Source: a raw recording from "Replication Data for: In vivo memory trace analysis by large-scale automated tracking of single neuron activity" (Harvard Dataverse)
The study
The authors image mushroom body Kenyon cell bodies in living adult Drosophila through a head window while air and octanol odour pulses are given, and track single nuclei with their software, Memotrack.

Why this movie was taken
It was deposited to validate nucleus tracking, not chosen for its activity. Three panels show one field, each 41 x 83 µm: left, nuclear mCherry (magenta); middle, calcium sensor GCaMP6f (green); right, GCaMP dF/F from black (0 or less) through purple and orange to pale yellow (1 or more), against a motion-aligned 41-frame running median. Spinning-disk confocal, 40x; lightly smoothed maximum projections of 45 planes 1.5 µm apart, so cells overlap. Motion and bleaching remain; motion can cause faint false dF/F signal. 250 frames, about 0.9 s each (perhaps nearer 1 s). The paper's protocol is 5 s pulses in steady airflow: air at 45 s, octanol 85 s, air 125 s, octanol 165 s; these do not match exactly. Approximate onsets, inferred partly from the signal and not logged: air near frames 52 and 132, octanol near 92 and 172. Training history is unknown.

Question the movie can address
Does Kenyon cell calcium signal change during the recording, when and in which cells, and how do air and octanol periods compare?

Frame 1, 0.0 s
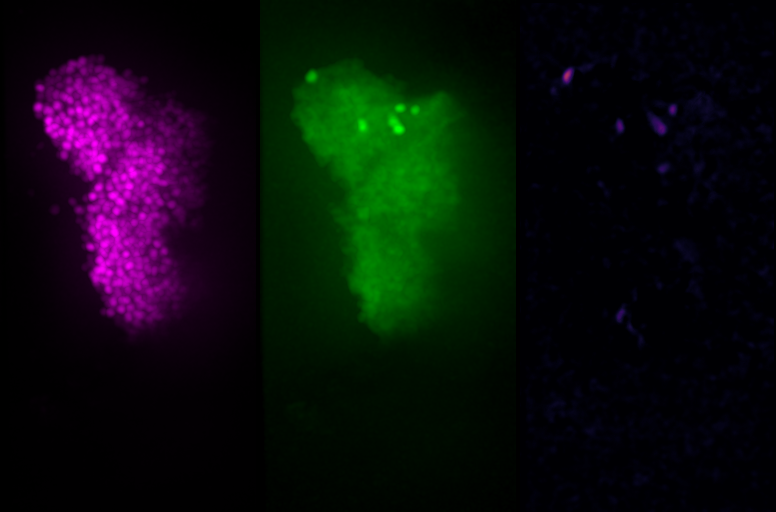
The mushroom body's Kenyon cells, which turn odours into a form the fly can learn from, are packed here as a cortex of cell bodies, each marked by its mCherry-labelled nucleus. GCaMP6f reports calcium in the same cells. The dendrites and axons that do the computing are not resolved in this view. From other work, each Kenyon cell samples a handful of projection neurons from the antennal lobe and fires only when several are active together. Feedback inhibition from the APL neuron raises that threshold further, so an odour typically recruits only a small, scattered fraction of cells. Calcium enters as they depolarise, and the soma signal is a slowed readout of that. The experiment will ask which cells respond to air pulses and which to octanol.

No pulse is expected yet, and the population is close to rest: GCaMP is dim and even across the cluster, and dF/F is near zero almost everywhere. About half a dozen somata in the upper cluster stand out as bright, through ongoing activity, high sensor expression or poor health; one frame cannot say which. One of them, at the margin, has clearly raised dF/F, perhaps a spontaneous transient. The fainter, elongated spots over the others may be motion at bright edges.

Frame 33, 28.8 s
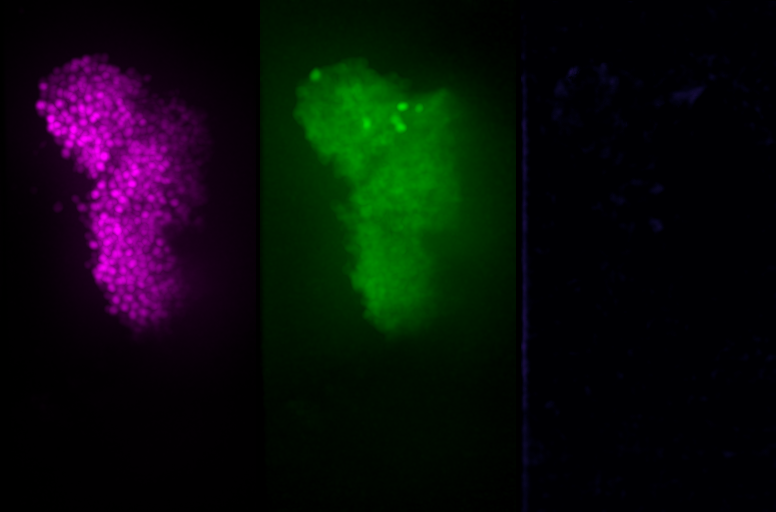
The Kenyon cells stay near rest through this stretch of steady airflow, before any pulse is expected. dF/F is close to zero across the cluster, and no scattered set of somata lights up. That fits the high firing threshold: background input rarely brings enough projection neurons together to fire a cell.

The half-dozen bright somata remain bright in GCaMP, though most are dimming slowly, while their dF/F has fallen to about zero. They therefore carry a high, gradually declining signal rather than firing in bursts. Heavy sensor expression or chronically raised calcium would both do this, and dF/F cannot separate them because the running baseline absorbs slow changes.

The marginal soma's raised dF/F flickers rather than decaying: it drops out within about 2 s, is strong again at 6.3 s and weaker near 19 s. Its own peak GCaMP meanwhile falls smoothly, with no matching upward step, so the flicker is most likely movement at a bright edge and my earlier suggestion of spontaneous activity loses its support. Broad faint bands along one flank near 4.5 and 24 s follow no cell outlines and come as the cluster slides away from that flank, so they are probably tissue movement.

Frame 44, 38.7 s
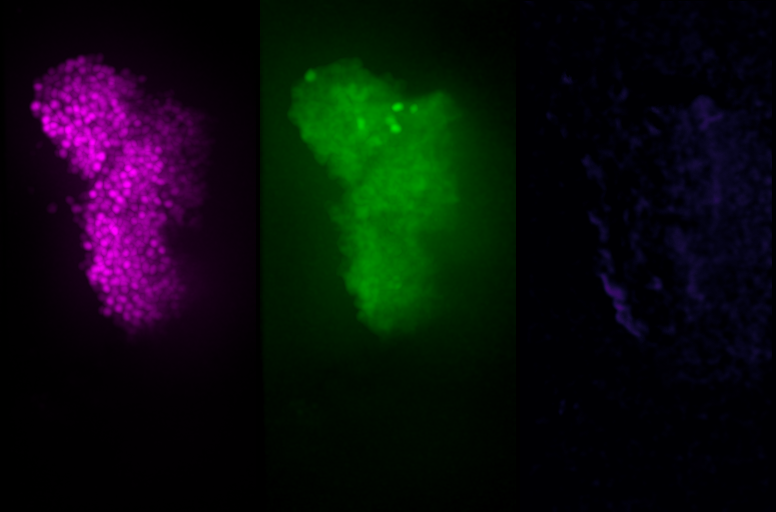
The Kenyon cells are still at rest just before the first expected air pulse; what changes is the brain's position. Between about 37 and 39 s the whole cluster slides sideways by under 1 µm, less than one cell body, and the mCherry nuclei shift together with GCaMP. Since mCherry does not sense calcium, this is tissue movement, perhaps from muscle contraction or the fly straining.

The dF/F now rises weakly as a thin rim along the flank facing the shift, and as a haze on the opposite flank that spreads beyond the cell bodies. Neither pattern picks out single somata, as sparse firing would, so residual misalignment and shifted background light are the likelier causes. A broad, weak rise in input is not strictly excluded.

Around 37 s the bright marginal soma and a spot near the cluster's lower edge briefly reached moderate dF/F, then faded. Short transients are possible, but both lie at edges, where motion misleads most.

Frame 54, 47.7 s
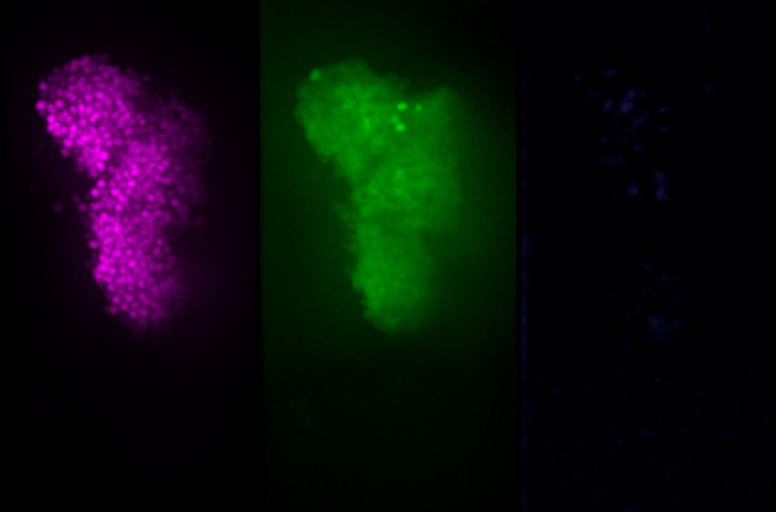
A few Kenyon cells fire briefly at the estimated onset of the first air pulse. At 45.9 s about half a dozen separate, soma-sized spots rise weakly to moderately, most of them inside the cluster, and the strongest gains about a third in GCaMP itself. The nuclei have moved only about 0.1 µm since the previous frame, and mCherry does not brighten with these cells, so movement does not explain them. They fade over the next 2 s to faint traces, as calcium would after a short burst.

This scatter is what sparse recruitment looks like, with a few cells crossing threshold as the airflow changes. In other work airflow alone evokes calcium in Kenyon cells, probably through Johnston's organ in the antenna [PMC2603598]; odour left in the air line would look the same. The onset was inferred partly from this signal, so from one event I can only call it a probable air response. Spots on the bright marginal soma and at the lower edge recur whenever the brain moves and should not be counted.

The brain is also rocking: mCherry nuclei and GCaMP shift together, back and forth by under 1 µm. The flank rim and haze vanish at 41.4 s and return at 43.2 s as the cluster moves back, which supports reading them as movement. The population as a whole remains near rest.

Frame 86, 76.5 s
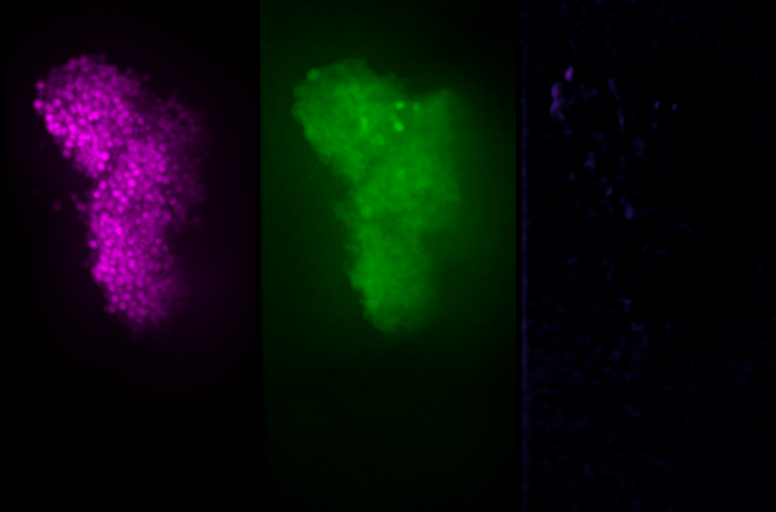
The few Kenyon cells that rose near 46 s are quiet by about 50 s, and no second scattered set lights up through the rest of the estimated air pulse (to about 51 s) or the 25 s after it. If that brief rise was a response to air, it was confined to the onset.

Only single cells stand out. A soma in the mid-cluster brightens by about a quarter at 50.4 and 51.3 s, then fades; it falls near the estimated end of the pulse, so an airflow-off response is possible. A soma near the lower flank is raised by about a fifth from roughly 57 to 60 s. One in the upper cluster rises similarly at 59.4 s and declines slowly to 66.6 s. Their mCherry does not rise with them, so these are probably real calcium transients. The last two, coming more than 10 s after the estimated onset, are more likely spontaneous than evoked.

The bright marginal soma's dF/F flickers at 51.3 and 55.8 s without a rise in its own peak GCaMP, which points to movement. The spots along the upper margin at 76.5 s trace the cluster's edge as nuclei and GCaMP edge together toward it by about 0.1 µm, so movement probably explains them too.

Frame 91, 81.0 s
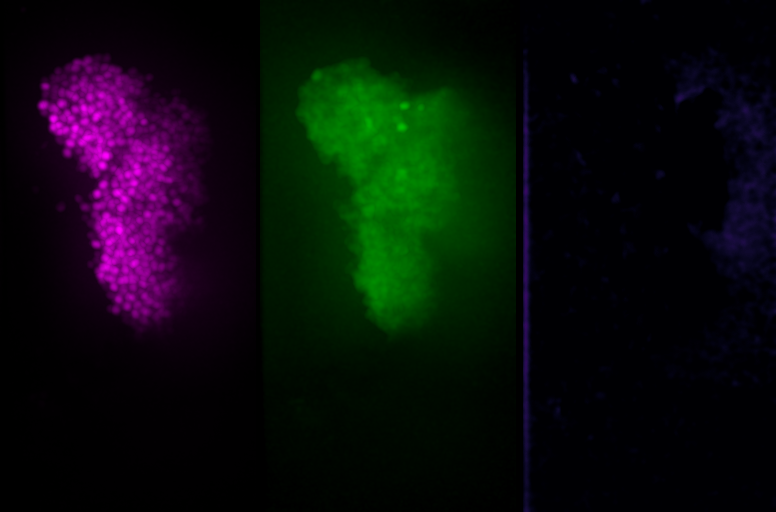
The Kenyon cell bodies remain near rest, but calcium is probably starting to rise in the neuropil beside them just before the estimated octanol onset (about 82 s). At 81.0 s a weak dF/F haze appears beyond one flank of the cluster, in a region with diffuse GCaMP glow but few nuclei, while the neighbouring somata stay near zero. It was absent at 80.1 s. One possible source is out-of-focus Kenyon cell dendrites in the calyx, where projection neuron input arrives, which could brighten before the somata.

The haze at 38 and 43 s came as the cluster slid away from this flank, and mCherry there brightened with it. Now the cluster is displaced the opposite way, toward this flank, it has moved only about 0.2 µm since the last frame, and mCherry in the region is slightly dimmer. Movement is therefore a poor explanation this time, although one frame cannot identify the structure.

The spots at the upper margin at 76.5 s had largely gone by 77.4 s as the nuclei shifted again, which supports reading them as movement. No scattered set of somata has yet been recruited.

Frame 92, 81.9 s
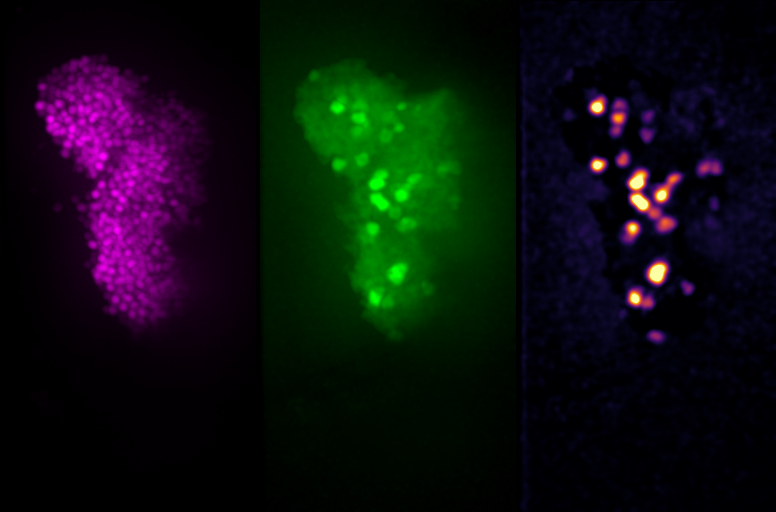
A scattered subset of Kenyon cells has just fired, the first strong population response and almost certainly the first octanol response. Within one frame, about two dozen soma-sized spots rise in GCaMP, roughly eight reaching dF/F near 1 or above, while most somata between them stay near zero. The nuclei shift by only about half a micron, and movement would not produce such strong, compact spots.

The responders are spread through the cluster among hundreds of nuclei, as expected if octanol drives a particular set of projection neurons and only cells receiving enough of them cross threshold; APL inhibition probably helps keep the rest quiet. Most of the somata that rose weakly at 45.9 s are among them and are now several times brighter, so the two events share some drive. Graded brightness may reflect different spike numbers, or depth and overlap. The steadily bright upper somata are not among the strong responders, so their brightness did not mark them as octanol cells.

The rise falls on the estimated onset, which was partly inferred from this signal, so latency cannot be measured. The flank haze weakens as the somata light up but has not gone, so the calyx reading stands. A faint glow also spreads along the opposite flank, perhaps light scattered from the active cells.

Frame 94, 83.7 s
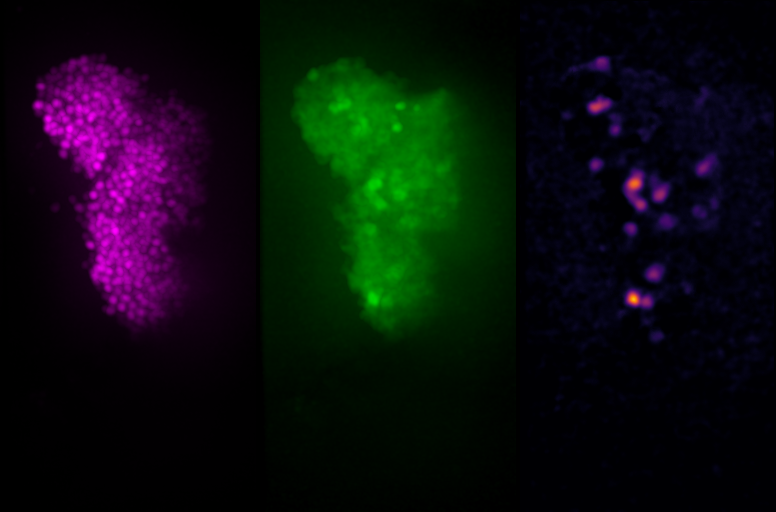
The octanol-recruited Kenyon cells are already quieting. The same scattered somata fade in place over about 2 s, and no comparable second set joins them. Most drop sharply within the first frame, from dF/F near 1 or above to moderate, and are weak by 83.7 s, so firing probably peaked in a brief burst and calcium is now being cleared by pumps and buffers.

If the pulse really lasts 5 s, this fall begins while octanol is still present. That would suggest an onset response cut short by adapting projection neuron input and by inhibition, including from APL, as other work describes. Without a logged valve time, a shorter pulse remains possible.

The cells do not fade equally: a soma near the lower margin stays relatively strong, while the large bright spot just above it falls to weak. Continued spiking or slower calcium clearance could explain this. One soma at the upper margin does the opposite, brightening by about half at 83.7 s, some 2 s after the rest, while its mCherry stays level. It is probably a late or independent firing rather than movement. The stretched spot below it looks like a fading responder beside a more slowly fading neighbour.

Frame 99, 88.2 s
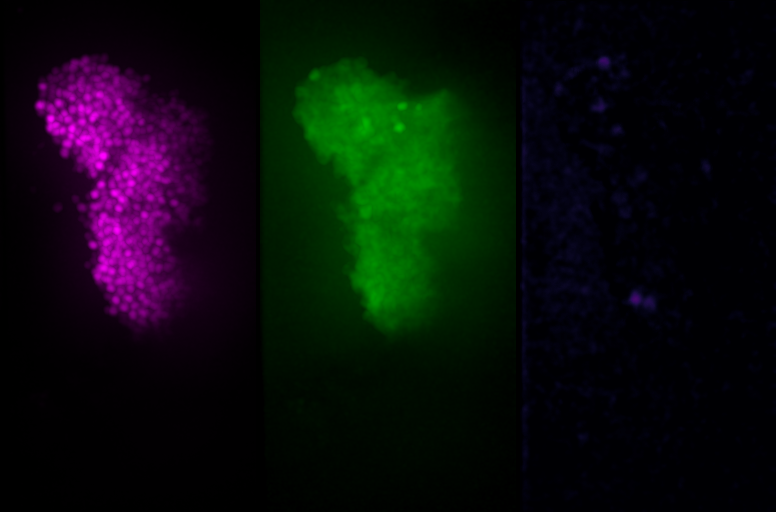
The octanol-recruited Kenyon cells have almost all returned to rest, about 6 s after they fired. The scattered somata fade in place, most of them to near-zero dF/F by 85.5 to 86.4 s. Their bright spots also vanish from GCaMP itself, leaving mainly the steadily bright somata, so the drifting baseline did not create this recovery. The smooth decline suggests that most cells had stopped spiking and were clearing calcium.

The soma near the lower margin and its neighbour decline more slowly and remain weakly raised. Without any new rise, slow clearance or a tapering spike train fits better than a second burst. No new set lights up around 87 s, when a 5 s pulse might end, so there is no sign of a distinct odour-off response, as some Kenyon cells show in other work [PMC5960692].

The late soma at the upper margin holds its rise instead of decaying, with GCaMP 30 to 45% above baseline and mCherry unchanged. It has probably kept spiking, or holds its calcium, after most responders fell silent. Prolonged responses outlasting an odour are common in Kenyon cell bodies in other work [PMC5960692], but a cell firing on its own account would look the same.

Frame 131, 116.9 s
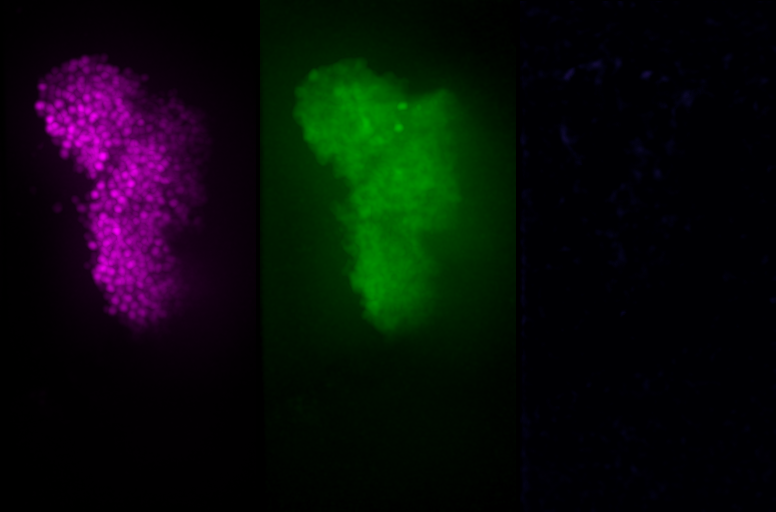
The Kenyon cell population completes its recovery and stays at rest between stimulus pulses. The slow pair near the lower margin is only a faint trace by 92.7 s, about 11 s after octanol recruited the cells, and its compact signal is gone by 98.1 s. The late soma at the upper margin stays raised until about 91 s and is back at baseline by 92.7 s, so it was active for some 8 s. No scattered set of somata lights up again in this stretch, so octanol left no lasting activity detectable in the cell bodies. Any memory-related change at Kenyon cell output synapses would not be seen here.

The later faint streaks at 102.6 and 107.1 s trace the cluster's outline, suggesting small movements rather than firing.

Several of the bright upper somata have dimmed in GCaMP and two nearly merge with their neighbours, while two stay distinct. The brightest have lost a third or more of their signal, against under a sixth for the tissue around them. Bleaching alone should dim all cells in proportion, so calcium may be falling slowly in some, or their depth or overlap has shifted. The running baseline hides such a slow decline in dF/F.

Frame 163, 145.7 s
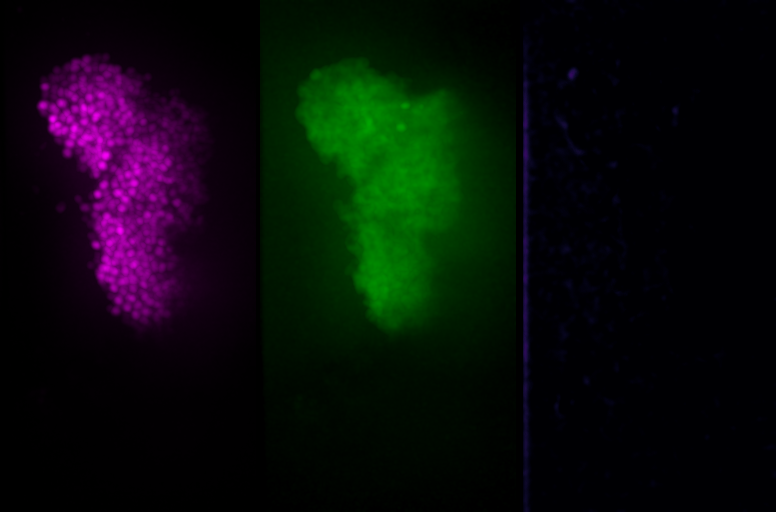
A small set of Kenyon cells fires again at the estimated onset of the second air pulse. At 117.9 s about eight separate somata rise within one frame, three in the mid-cluster reaching dF/F near 0.4, and they fade over about 3 s. The nuclei move less than 0.2 µm and mCherry does not brighten, so this is calcium. Nearly all of these cells also responded to octanol, but their summed response is only about a tenth as large. Most of the spots seen at 45.9 s, 72 s earlier, return in the same places, now stronger. Two events matching the estimated air onsets make an air response likely.

The overlap has at least two readings. The change in airflow may itself drive these cells, as in other work where airflow evokes Kenyon cell calcium [PMC2603598], with octanol adding more. Or traces of octanol in the air line may weakly drive the most sensitive octanol cells. The stronger second response would fit contamination after the octanol pulse.

One soma on the flank then brightens briefly at 125.1 s, by about half, and stays weakly raised until about 131 s without a steady rise in mCherry, so it probably fired on its own. The flank bands and haze near 127 s come as the brain slides, and the largest slide, about 1 µm near 139.5 s, brings no firing. By 145.7 s the population is at rest.

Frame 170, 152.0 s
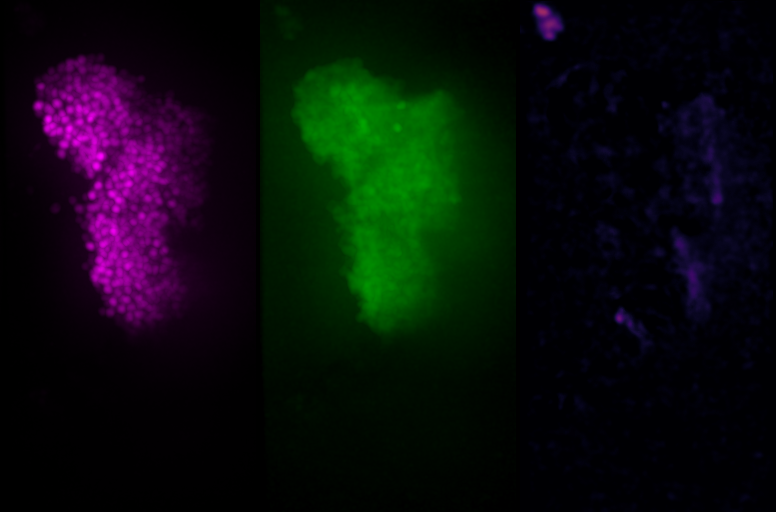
The Kenyon cell population is still at rest just before the second expected octanol pulse (about 154 s), while the brain keeps moving. By 152.0 s the mCherry nuclei and GCaMP have shifted together by nearly 1 µm since 145.7 s, slightly more at the lower end of the cluster than at the upper, so the tissue is tilting or bending as well as sliding. Faint nuclei also emerge along the flank of the lower cluster, suggesting that cells at another depth have entered the imaged volume.

The dF/F haze lies along this same flank and is no stronger than movements of this size usually bring, with mCherry brightening there too, so displaced tissue explains it better than recruited cells or calyx calcium. The moderate patch well outside the cluster coincides with newly visible GCaMP and perhaps faint mCherry, so it is probably other tissue moving into view. The compact signal at the lower margin is also suspect. The fly may be straining, but its behaviour is not recorded. No scattered set of somata lights up as at 81.9 s.

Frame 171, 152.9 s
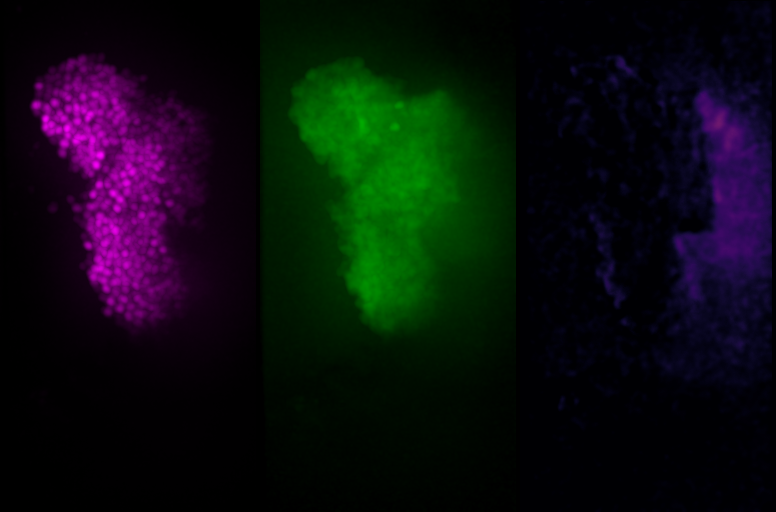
Calcium has begun to rise in tissue beside the Kenyon cell bodies, probably neuropil, while the somata have not visibly fired. Within one frame, dF/F rises broadly to about 0.3 in GCaMP in the notch of the cluster's flank and the area beyond it, while nuclear mCherry there changes by only a few per cent. That suits the calyx, where projection neuron input reaches Kenyon cell dendrites, though this view cannot identify it. The rise stops sharply at the cluster, perhaps because the maximum projection hides dim glow behind brighter somata.

Nuclei and GCaMP slide together by only about 0.2 µm, and earlier movements of similar extent raised this region by a third as much or less. Movement therefore accounts for a small part of the signal, including the thin line on the opposite lower flank, which is probably misalignment. The bright patch outside the cluster has vanished, supporting passing tissue rather than activity there.

A weaker haze appeared at 81.0 s, one frame before the first octanol burst, and about 72 s separate the two, matching the estimated octanol spacing. Neither brief air-onset rise was preceded by anything comparable.

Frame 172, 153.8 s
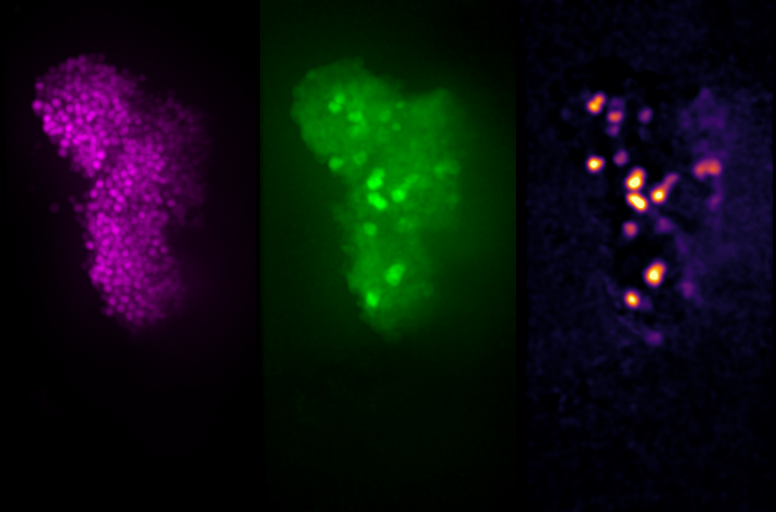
Octanol has almost certainly recruited Kenyon cells for a second time. Within one frame, about twenty scattered soma-sized spots brighten in GCaMP, six or seven of them reaching dF/F near 1, while most somata between them stay near zero. The nuclei barely move, so motion cannot explain this.

The burst follows the first by about 72 s and is several times larger than the rise at either estimated air onset, which supports an odour-driven response. Once brain movement is allowed for, nearly every spot falls within about half a micron of one from the first burst, where only a few per cent would by chance. Largely the same cells have therefore responded again, as expected from fixed projection neuron wiring. On average they reach about three-quarters of their first response, so the input or the cells may have adapted.

The neuropil haze again came one frame before the somata and weakens as they light up. This repeat strengthens the calyx reading: synaptic and dendritic calcium may rise and fall faster than soma calcium. Planes within a volume are imaged at different moments, however, so an odour arriving mid-volume could show first in whichever planes came later, and the true delay is uncertain.

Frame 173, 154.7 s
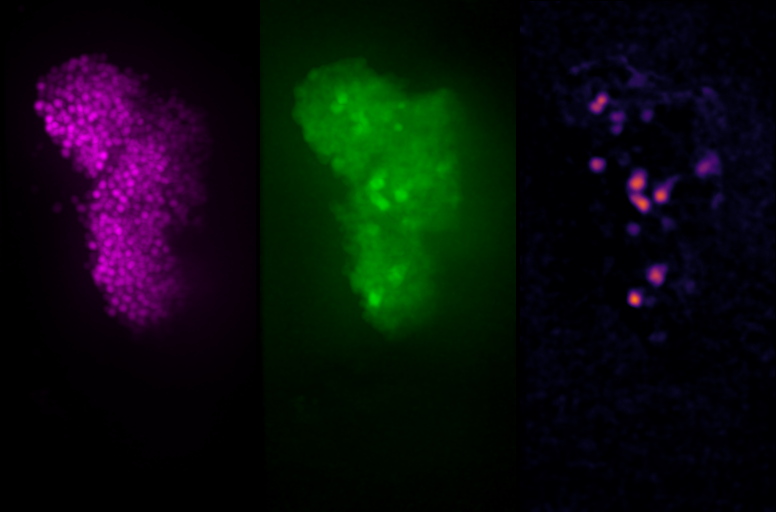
The Kenyon cells recruited by octanol are already past their peak, about a second after lighting up. The same scattered somata fade in place, the brightest falling from dF/F near 1 or above to moderate, and no new set joins them. As in the first burst, firing seems to be concentrated near onset. If the pulse lasts 5 s, the odour is probably still present, so adapting input and APL inhibition remain likely causes.

The cells again decay unequally. The smaller soma near the lower margin now outshines the large spot above it, which was the stronger a frame ago. The same pair diverged this way after the first burst, strengthening the case that the same cells responded twice, with similar dynamics.

The flank haze has almost gone while somata remain raised, as expected if calyx calcium clears faster. However, the nuclei and GCaMP also slid together by about half a micron, so movement may contribute; it probably explains the new thin lines at the upper margin.

